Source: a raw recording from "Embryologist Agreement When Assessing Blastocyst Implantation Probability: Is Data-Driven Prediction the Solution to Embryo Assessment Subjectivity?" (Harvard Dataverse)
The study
143 time-lapse recordings, each of one human IVF embryo, were collected so that embryologists and a model could grade the videos for implantation probability; three embryologists also gave morphology scores. There are no treatment or control groups. This embryo's grade and outcome are not given.

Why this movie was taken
It is one recording of the collection, not chosen for what it shows, and may be uneventful. It shows one living embryo in a round culture microwell of a time-lapse incubator (type inferred); the large ring is the well wall. Grey is label-free transmitted light at one focal plane; there is no fluorescent marker. 469 frames, about 15 min apart (slightly uneven), run from 0.4 h to 117.7 h on the instrument's clock (zero inferred to be insemination); frame 100 = 25.2 h, 200 = 50.2 h, 300 = 75.3 h, 400 = 100.4 h. No stimulus is recorded; insemination method and culture conditions are unknown. Pixel size is unknown. Labels were blanked, frames shrunk from compressed video, contrast fixed, no registration; footage after the embryo left view was cut. Abrupt whole-field shifts in position, focus or brightness are probably instrumental. Structures outside the one plane may be missed.

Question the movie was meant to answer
How does this embryo's appearance change over the recording, what events can be seen, and when?

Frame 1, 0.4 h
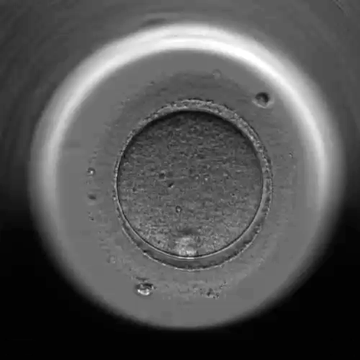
The system is a single human egg at the very start of development, one large cell inside its zona pellucida, the glycoprotein coat that will hold the dividing cells together. In human embryos generally, sperm entry triggers calcium oscillations that release the egg from metaphase II arrest. It then extrudes a second polar body, forms two pronuclei and cleaves without growing, running mostly on maternal RNA and protein until the embryonic genome takes over around the 4- to 8-cell stage. Compaction and a fluid-filled blastocyst normally follow by about day 5, so this recording of nearly 118 h can test whether and when this embryo reaches each step.

At 0.4 h the egg is one undivided, nearly round cell with evenly granular cytoplasm and a smooth, intact membrane. It almost fills the zona, leaving only a narrow perivitelline space. No pronuclei are visible, as expected so soon after insemination, and no polar body is clear in this plane. A paler cortical patch at one edge may be an organelle-poor region or an out-of-focus polar body; I cannot tell which. The surrounding cumulus cells are already gone, which suggests sperm injection, though the method is unrecorded. Fertilisation itself is not yet demonstrated.

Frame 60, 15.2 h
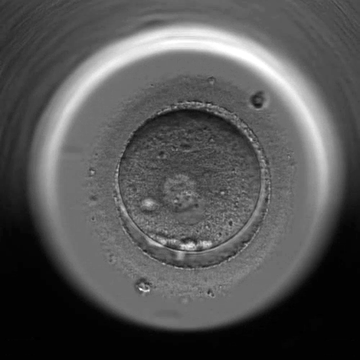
The egg has been activated and is now a pronuclear zygote. A refractile, out-of-focus body appears over the egg at about 2.7 h, when the second polar body is normally extruded, so it is probably that polar body. It wanders and elongates, and by 12.2 h it has apparently split into a spot beside the nuclei and material at the cell edge. Amoeboid and fragmenting second polar bodies are described in human zygotes (PMC11989818).

Chromatin has meanwhile been enclosed in new nuclear envelopes. A faint round nucleus is discernible by about 7.9 h, and by 11.2 h a second, smoother one with a crisp outline touches it. The two then overlap, and at 15.2 h small dark bodies, probably nucleolar precursors, gather near their interface. The maternal and paternal genomes are therefore probably side by side, normally brought together by sperm-centrosome microtubules and dynein, and are probably replicating DNA. One plane cannot exclude a further pronucleus.

The cell has also shrunk slightly, widening the perivitelline space beside the pale patch, which has become a row of refractile bodies. No cleavage has occurred.

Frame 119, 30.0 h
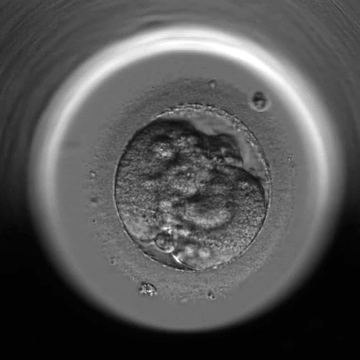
The zygote has completed its first mitosis, but the daughters do not settle into a tidy two-cell stage. The nuclear area moved toward the cell centre by 20.2 h, with dark nucleolar precursors clustered where two round outlines overlap, supporting two pronuclei. Both are sharp at 21.2 h, fade at 21.5 h and are gone by 21.7 h, implying nuclear envelope breakdown and entry into mitosis. The cell surface flattens and ruffles at 24.0 h. By 24.2 h, about 2.5 h after breakdown, a furrow, normally cut by an actomyosin ring, separates two large cells; one end lies beside the presumed polar-body material.

Blebs or small fragments already line this furrow. Between 25.2 and 26.5 h the cells shift within the zona, and at 26.5 h a sizeable third lobe bulges from the cleft. It flattens against one blastomere from about 27.7 h and no longer stands out by 28.5 h, so it was probably largely resorbed, although break-up or movement out of plane is possible. Fragments remain at 30.0 h. Human two-cell embryos usually wait about 10–12 h before dividing again, so this is probably cortical instability and fragmentation, though an abnormal early division remains possible. No nuclei are clear enough to decide.

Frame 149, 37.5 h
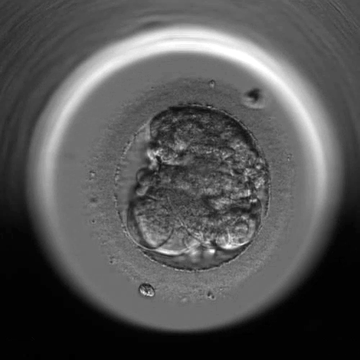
The embryo goes through its second round of cleavage, with the two blastomeres only slightly out of step. Both stay large and undivided through 34.7 h, while small fragments persist in the cleft between them. At 35.0 h one blastomere has split into two rounded daughters, giving three main cells, while its sister is still whole. By 35.5–35.7 h a notch divides the sister's outline too, so it has probably also cleaved, making about four cells plus fragments. The cells then rearrange within the zona through 37.5 h; overlap in this one plane prevents a firm count.

The first daughter divided about 11 h after first cleavage, a typical human second cycle. This favours the lobe seen at 26.5 h having been fragmentation rather than an early division. A lag of roughly half an hour between sisters is common in human embryos and probably reflects independent entry into mitosis. Fragments still line the contacts, so some cytoplasm has been lost from the blastomeres.

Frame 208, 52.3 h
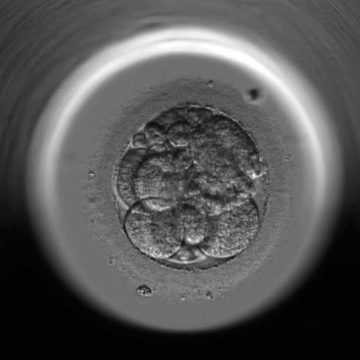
The embryo pauses at roughly four cells and then enters its third round of cleavage. From 40.0 to 47.3 h the large blastomeres keep their outlines and general arrangement, consistent with an interphase spent copying DNA, while small fragments shift and change around their contacts. This stable phase supports the earlier estimate of about four cells.

Between 47.3 and 49.8 h the cells rearrange and a new rounded profile appears beneath the large lateral blastomere, which still looks whole. By 52.3 h that blastomere's territory holds smaller overlapping cells, and two similar rounded cells lie below with a smaller body between them. Division has thus begun about 12–15 h after the previous round, again unsynchronised, and near the usual human timing. I estimate six to eight cells, but overlap and fragments prevent a count.

The fragments persist, now clustered at one edge. The major wave of embryonic genome activation is normally expected around now, but these frames cannot show it. Cell borders remain distinct, so compaction has not begun.

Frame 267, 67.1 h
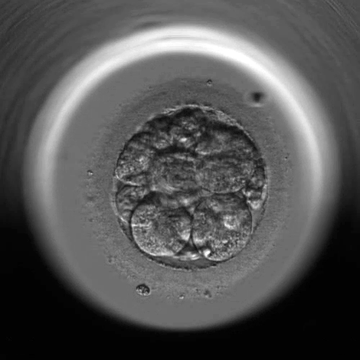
The embryo spends most of this interval paused at roughly eight cells, then probably starts its fourth round of cleavage. From 54.8 to 64.6 h the large cells keep nearly the same arrangement. The two rounded cells opposite the main fragment cluster stay whole and press together, while the crescent-shaped cell against the zona also stays undivided.

Between 64.6 and 67.1 h that crescent gives way to two smaller cells separated by a sharp notch, most simply explained by cytokinesis, and the central cells shift at the same time. Rotation bringing other cells into this plane remains possible. A pause of roughly 12–15 h fits a cycle of DNA replication and growing reliance on embryonic transcripts, though neither is visible here.

Only part of the embryo appears to have divided, continuing its asynchrony. Fragments persist at the same edge and beside the lateral cells without clear resorption. Most cell outlines are still rounded and distinct, so adhesion and cortical tension have not yet produced compaction.

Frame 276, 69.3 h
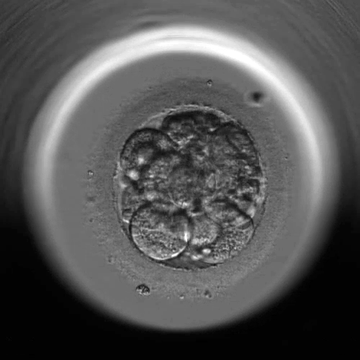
The embryo rearranges quickly, with changes within half an hour, which suggests that its fourth round of cleavage is continuing, but no completed division can be established. Both paired cells, whole at 67.1 h, are crossed by curved borders from 67.6 h. One shows two overlapping profiles by 67.8 h, and by 69.3 h a smaller rounded profile also sits against its partner. It may have divided, although neighbouring cells overlapping in depth would look the same, since the borders appear in both cells together. The partner remains a single rounded outline; the line crossing it could be a neighbour's edge.

The lower of the two lateral bodies seen at 67.1 h is gone by 67.6 h, and a clear, vesicle-like body occupies that space at 68.1–68.6 h; besides cytokinesis, a fragment, bleb or cell at another depth is possible there.

Central borders have become harder to trace, probably through crowding by smaller cells. Early adhesion is possible, but outer cells still bulge separately, so compaction is not established.

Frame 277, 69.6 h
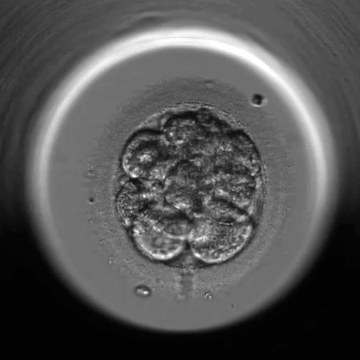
The embryo's coat has been breached. A straight-sided channel, not visible a quarter-hour earlier, now crosses the zona from the perivitelline space to its outer edge beside the paired cells, where the zona looked evenly granular at 69.3 h. The focal plane changes in the same step, as debris outside the zona shows, so refocusing could have unmasked an older hole. But cells do not cut so clean a slot in 15 minutes, and the joint change suggests that the dish was handled. The zona was probably opened by laser or needle, either to assist hatching or to prepare for later biopsy; day-3 embryos are opened this way in some clinics (PMC5760060). No procedure is recorded. The cells beside the channel keep smooth outlines, with no sign of lysis.

Differences between cells across this step are mostly a change of depth and not a burst of division. One paired cell is a single large granular body; its partner is overlapped by an oval profile, either a daughter or a neighbour. A granular, cell-like body lies against the lateral zona below the notch, where only a clear vesicle was seen.

Deep clefts still separate the rounded outer cells, so adhesion has not yet flattened them into a compacted morula.

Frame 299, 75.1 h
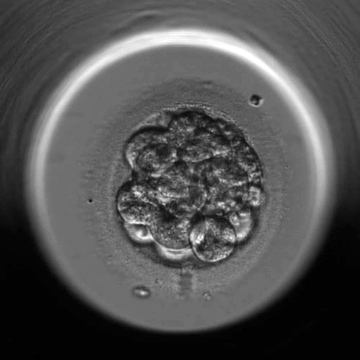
The embryo is continuing its fourth round of cleavage, one cell at a time. The oval profile over one of the paired cells rounds up into a smaller granular cell by 71.3 h, with a pale crescent behind it, probably its sister at another depth. The other paired cell keeps its large outline until 72.3 h. By 73.3 h a compact, sharply bounded cell occupies part of its territory, and a pale profile remains beside it against the zona. Division is the simplest reading; rotation or a fragment in the pale space remains possible.

The lateral cell below the notch stays whole and rounded to 74.1 h, then shows internal borders at 75.1 h, perhaps dividing or overlapped.

I estimate ten or more cells, plus persistent fragments. Rounded outlines and clefts show that cortical tension still outweighs adhesion, so compaction has not begun.

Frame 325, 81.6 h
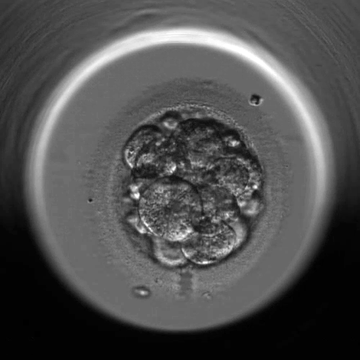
The embryo is still reorganising as separate blastomeres and has not compacted, and two of its cells may have merged. The lateral cell and its lower neighbour, separated by a cleft at 72.8 h, are divided only by a crease at 75.1 h. By 76.1 h one smooth, bean-shaped outline spans both territories, and it rounds up from 78.3 h into a single large cell by 81.6 h, about 1.4 times as wide as either earlier profile. Simple addition of two such volumes predicts about 1.26, so fusion is plausible and would leave a cell with extra genomes. Fusion and failed cytokinesis, together called reverse cleavage, were seen in about a quarter of biopsied human blastocysts (PMC9356443). A whole cell rotating into focus remains possible, and no nuclei are clear enough to decide.

This cell has drawn away from the lateral zona, where small fragments now occupy the gap. Blurred borders among the upper cells at 77.3 h are followed by distinct rounded profiles from 79.4 h, so any flattening was not sustained. Human embryos often begin compacting around now; here cortical tension probably still outweighs E-cadherin-based adhesion. My count of ten or more cells is less secure.

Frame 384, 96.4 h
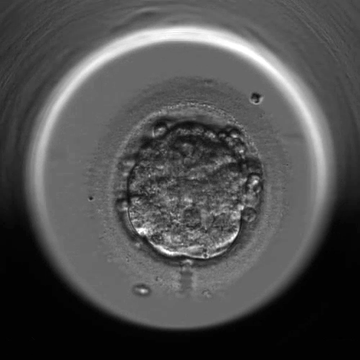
The embryo has compacted, turning from a cluster of separate blastomeres into a morula. The large cell of 81.6 h is no longer recognisable by 86.6 h, when the embryo looks lumpier and built of smaller cells. It may have divided or rotated away, so whether it carries extra genomes stays unresolved. By 89.1 h the cells have merged optically into two lobes with a deep cleft between them. One lobe is largely smooth at 91.4 h while cells at the opposite end still bulge separately; by 93.9 h most have joined, and at 96.4 h one nearly continuous outline encloses the mass.

In human embryos, rising actomyosin tension at outer surfaces, with E-cadherin holding the contacts, pulls cells together this way; that probably happened here. The mass has also drawn in, widening the perivitelline space, where fragments remain excluded instead of being absorbed. The timing is plausible, perhaps slightly late. No blastocoel is visible yet.

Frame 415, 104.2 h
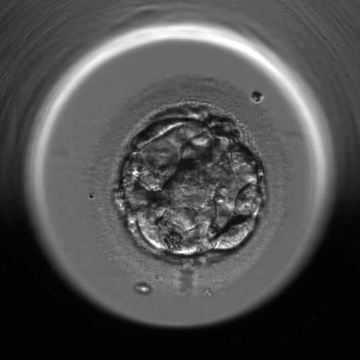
The morula is probably starting to cavitate, although its fluid has not yet gathered into one clear blastocoel. It stays compact and granular through 98.9 h. At 100.2 h internal borders reappear, and cells at the edge opposite the main fragment cluster bulge apart. Pale, smooth spaces open beneath the upper surface by 101.7 h and enlarge by 102.9 h. At 104.2 h several pockets bounded by thin curved membranes lie around a granular central mass, which may include future inner cells.

In human embryos, outer cells seal with tight junctions and pump sodium inward, drawing water that forms small lumens and then a shared cavity. That fits the mass widening until it nearly fills the zona, closing the lateral perivitelline gap and pressing fragments to the edge. Intracellular vacuoles or partial decompaction could explain some of the clear spaces and bulges. A dark granular body near the lower edge may be a degenerating cell or fragment. The zona has not visibly thinned.

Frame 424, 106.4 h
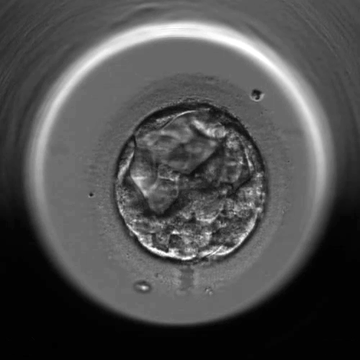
The embryo has become an early blastocyst, as fluid that lay in several pockets gathers into a shared blastocoel. The clear space beneath the upper surface grows steadily through 104.9 h and reaches down the lateral side by 105.2 h. It has a sharp angular border by 105.7 h, and a second clear area opens toward the opposite side by 106.2 h. This progressive joining makes vacuoles or partial decompaction, which I raised at 104.2 h, less likely as the main explanation.

Sodium-driven water entry behind tight junctions probably raises the pressure. Thin cells now line the cavity and polygonal borders cross it, consistent with stretching trophectoderm. The embryo rounds out against the zona, and the fragment cluster is squeezed into a narrow rim. Granular cells crowd the opposite pole; an inner cell mass cannot yet be picked out among them.

The dark granular body sits inside a rounded outline from 104.9 h, perhaps debris engulfed by a cell or a dying cell, and is indistinct by 106.4 h.

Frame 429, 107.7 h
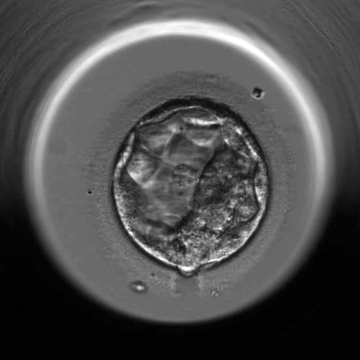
The blastocyst is expanding, and its wall has begun to herniate into a gap in the zona. The clear pockets join into one large blastocoel by 106.9–107.2 h, and a long, sharp border now separates it from granular cells massed along one side. The embryo also becomes slightly larger, as expected if trophectoderm ion pumping keeps drawing in water behind sealed junctions. Polygonal borders over the cavity fit stretched trophectoderm.

At the lower pole the wall forms a small point by 106.9 h, which rounds into a distinct bulge by 107.7 h. It lies at the inner mouth of the straight-sided channel that has crossed the zona since 69.6 h, about 37 h before the point forms. The embryo is therefore using an opening that was probably made from outside, and has not dissolved or torn its own way out here. After assisted hatching, human blastocysts typically herniate as soon as the blastocoel expands, without first thinning the zona (PMC5760060). Fluid pressure probably pushes the wall in; hatching is only beginning.

A rounded granular body over the cavity may be a cell or debris. The granular mass probably includes the inner cell mass, but no boundary defines it.

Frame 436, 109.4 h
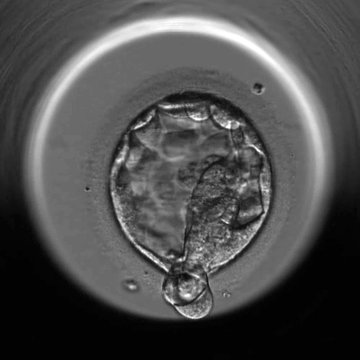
The blastocyst has started hatching in earnest: cells have passed through the zona opening and now bulge outside it. The small hernia of 107.7 h lengthens gradually to 108.2 h, then grows rapidly by 108.7 h into a protrusion reaching beyond the channel. By 109.4 h it is two overlapping rounded profiles, one granular and one with a pale centre, probably trophectoderm cells and perhaps a small fluid pocket.

The blastocoel stays open and the embryo still enlarges slightly, so this is not deflation. Continued fluid pumping probably pushes cells out through the weakest point, and cell crawling may help; the frames cannot separate them.

The granular mass changes too: its far end rounds off by 108.9 h, and it becomes a long, sharply bordered column running down to the opening. Cells are probably being drawn toward the exit. The column may contain the inner cell mass, which would then lie close to the opening, but its identity is unproven. Fragments remain inside against the opposite wall.

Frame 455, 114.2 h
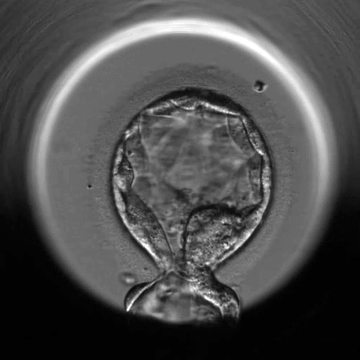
The blastocyst continues to hatch, but in a pulse rather than a steady push. The herniated part swells around a clear, fluid-filled space through 110.9 h, shrinks by 111.7 h to a cluster of cells with no obvious cavity, then refills by 112.7 h and broadens to 114.2 h. Its true size is hidden by the dark edge of the field. The main blastocoel stays open throughout, so fluid was probably lost through a brief leak or pushed back through the neck, then restored by continued trophectoderm pumping. Cell contraction may also have driven the retreat.

The granular column shortens toward the opening and becomes a compact, rounded mass, with a granular strand running out through the neck by 113.4 h. On the opposite wall a cell or group of cells stretches into a spindle tapering toward the exit. Cells are therefore probably being drawn out, though crawling and pressure remain inseparable. The mass is now a stronger inner cell mass candidate, still unproven. The neck stays narrow, leaving a figure-eight embryo still largely inside its zona.

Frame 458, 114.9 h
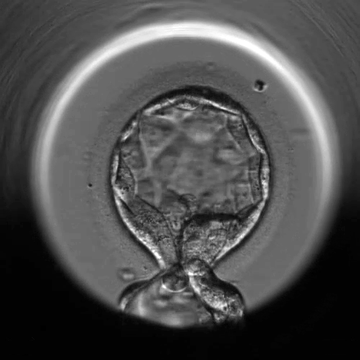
The blastocyst keeps moving cells through the narrow zona opening, and the neck is now packed with them. In the neck, a shallow curved membrane at 114.2 h deepens by 114.4 h. It then bulges as a rounded granular body into the herniated cavity by 114.7–114.9 h, probably a cell or part of one squeezing through. The granular strand beside it thickens outside the zona, while the inner cell mass candidate narrows and its cavity-facing border flattens and sinks toward the exit, consistent with material passing from mass to strand.

By 114.9 h the strand ends in a rounded cap across the neck. It may be a separate cell overlapping the mass, or the tissue may be pinching there; a split inner cell mass is not shown.

The spindle-shaped wall cells broaden toward the neck, nearly closing the gap in this plane. The hernia widens slightly while the main blastocoel stays open and barely changes size, so no collapse drives this movement. Pressure, contraction and crawling all remain possible.

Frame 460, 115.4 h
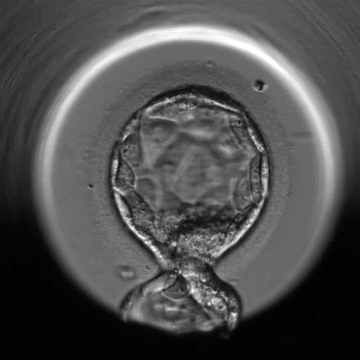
The blastocyst keeps feeding cells into the zona opening. The inner cell mass candidate loses height in both quarter-hour steps, its cavity-facing border sinking toward the exit until only a low, broad wedge remains above the neck. The granular strand outside stays thick and gains bright, vesicle-like granules by 115.4 h. This fits further transfer from mass to strand, although tilting out of plane could also shorten the mass. The granules might reflect strain on squeezed cells, but they are not evidence of death.

The opposite wall cells lose their smooth spindle outline as granular tissue fills the gap beside the mass, so both sides now converge at the neck. In the hernia, a pale, flattened profile appears beside the emerged rounded body at 115.2 h and persists, probably a neighbouring trophectoderm cell spreading or coming into focus.

The rounded cap still marks a border across the neck, so tissue continuity there remains unresolved. Hernia and main blastocoel keep nearly the same width, so this is local remodelling without collapse; contraction, crawling and sustained pressure could all contribute.

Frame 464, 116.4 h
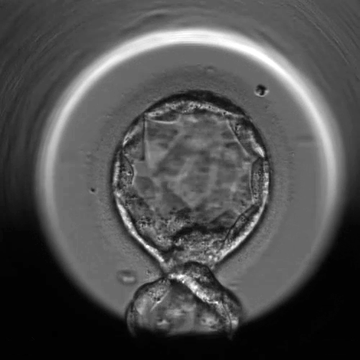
The hatching blastocyst goes through another, smaller pulse outside the zona. The hernia narrows sharply by 115.7 h, is smallest around 115.9 h and partly refills by 116.4 h, while the main blastocoel keeps its width. As the hernia narrows, the whole embryo slides about 6% of its width back toward the well wall, having been pushed away while the hernia widened before 115.4 h. The hernia was therefore probably pressing on the wall and has genuinely lost volume. A brief local fluid loss, return flow through the neck or contraction of the emerged trophectoderm would explain this, followed by renewed filling; the field edge still hides the far end.

The emerged rounded body disappears, and a pale neighbour lengthens along the wall into a granular, plate-like cell. The strand first thickens at 115.7 h, when granular tissue looks continuous across the neck, then thins to a narrow band as the hernia refills, perhaps stretched or turned edge-on. The rounded cap reappears from 115.9 h, so a fixed separation at the neck is less likely than overlap.

The inner cell mass candidate sinks only slightly, and a cleft now separates it from the wall cells I described as converging, so bulk transfer has slowed or paused.

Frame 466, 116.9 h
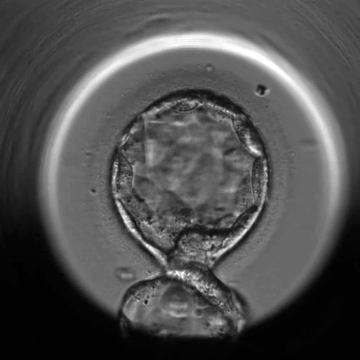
The hatching blastocyst is re-inflating the part outside its zona. The hernia widens in both quarter-hour steps and its clear cavity grows more open, while the main blastocoel keeps its width. Refilling after the 115.9 h minimum therefore continues without visible cost to the main cavity, probably by trophectoderm pumping or flow through the neck. The emerged plate-like wall cell loses its sharp inner edge and becomes a thin, granule-dotted sheet, as expected if filling stretches it.

The strand thickens again by 116.7 h even as the hernia widens, so stretching alone does not explain its thinning at 116.4 h; tilting or renewed cell movement fits better. The rounded cap flattens against it.

The inner cell mass candidate hardly sinks, but its border sharpens into a shoulder beside the cleft and runs smoothly into the spindle-shaped wall cell opposite. Slight contraction or adhesion is possible, but polygonal borders over the blastocoel blur at 116.9 h, so a small focal change may contribute. Net passage through the neck is not evident.

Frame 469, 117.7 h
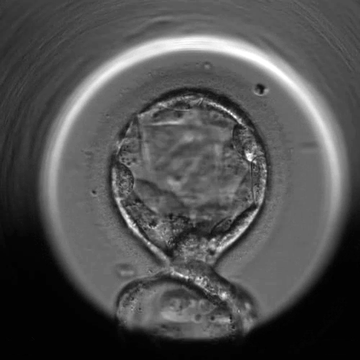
The blastocyst keeps re-inflating its hatched part, and the recording ends with hatching incomplete. The hernia widens gradually through 117.7 h around an open cavity, while the main blastocoel keeps nearly the same width. Local trophectoderm pumping or a small flow through the neck could supply the fluid.

The inner cell mass candidate remodels fastest after 117.2 h. Its flat cavity-facing border becomes a smaller, sloping dome by 117.4 h, and a lens-shaped wall cell becomes distinct between it and the spindle-shaped cell. The strand outside thins as its brightest granules shift farther from the neck, and the cap beside it elongates in the same direction. Cells are probably being drawn outward again, so the pause I inferred was short, although tilting could mimic this.

Several wall cells inside the zona become thicker and rounder, one markedly so. Local easing of wall tension or cell contraction could explain this; no division is visible. The inner cell mass remains unproven.

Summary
A human embryo first divides a fixed volume of egg cytoplasm, then joins its cells into a sealed epithelium that pumps fluid and escapes the zona. Here the egg formed a pronucleus by 7.9 h, and a second outline lay against it from about 11 h. Both vanished by 21.7 h, and first cleavage was visible at 24.2 h, with fragmentation. Slightly unsynchronised divisions gave about four cells by 35.7 h, roughly six to eight by 52.3 h and perhaps ten or more by 75.1 h. Between 69.3 and 69.6 h a straight channel appeared across the zona, probably cut in the laboratory. Compaction developed from about 89 h and was nearly complete at 96.4 h, probably driven by cortical tension and E-cadherin adhesion, leaving fragments outside the mass. Fluid pockets opened from 101.7 h and joined into one blastocoel by about 107 h, consistent with ion pumping behind trophectoderm tight junctions. The wall entered the zona channel by 107.7 h and emerged by 108.7 h. The hatched part then deflated and refilled in pulses. Hatching was incomplete at 117.7 h.

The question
The movie answers the question partly: the main sequence is clear, but cell-level detail is not. One undivided cell at 0.4 h becomes two by 24.2 h, many rounded blastomeres by 67.1 h, a compacted morula at 96.4 h, a cavitated blastocyst by 106.4–107.2 h and a hatching, figure-eight blastocyst at 114.2 and 117.7 h. The zona channel at 69.6 h and the hernia minima near 111.7 and 115.9 h are also clear. Exact pronuclear number, polar bodies, cell counts after four cells, individual divisions and a possible cell fusion at 64–82 h, and inner cell mass identity remain uncertain, because one plane hides overlapping cells and focus changed at 69.6 h. Implantation potential cannot be read from this movie.

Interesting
1. The zona channel is first seen in one quarter-hour step at 69.6 h, about 38 h before the wall bulges into it. The outline then widens only about 6% before herniating, whereas two other embryos of this collection, with no channel visible, widened by roughly half or more. The embryo probably used an artificial opening instead of stretching its zona, as described after assisted hatching (PMC5760060; confident, though focus changed in the same step). Clinic records would settle this.

2. The hernia shrank and refilled twice while the main blastocoel stayed open and nearly constant in width. In the second pulse the embryo recoiled toward the well wall, so the hernia had probably been pressing on it. The narrow neck may partly separate two fluid compartments, with local leak or contraction (pulses confident, mechanism uncertain). Volumetric imaging with a fluid tracer, and separate Na⁺/K⁺-ATPase and myosin inhibition in donated embryos, could distinguish these.

3. The inner cell mass candidate shortened at the neck as a granular strand extended outside. Embryonic cells may be squeezed through, or these may be trophectoderm (low confidence). Splitting is a proposed risk, but figure-eight blastocysts with a trapped inner cell mass did not give more identical twins in one clinical series (PMC5760060). NANOG, SOX2, GATA6 and GATA3 staining with three-dimensional imaging would show which cells pass.

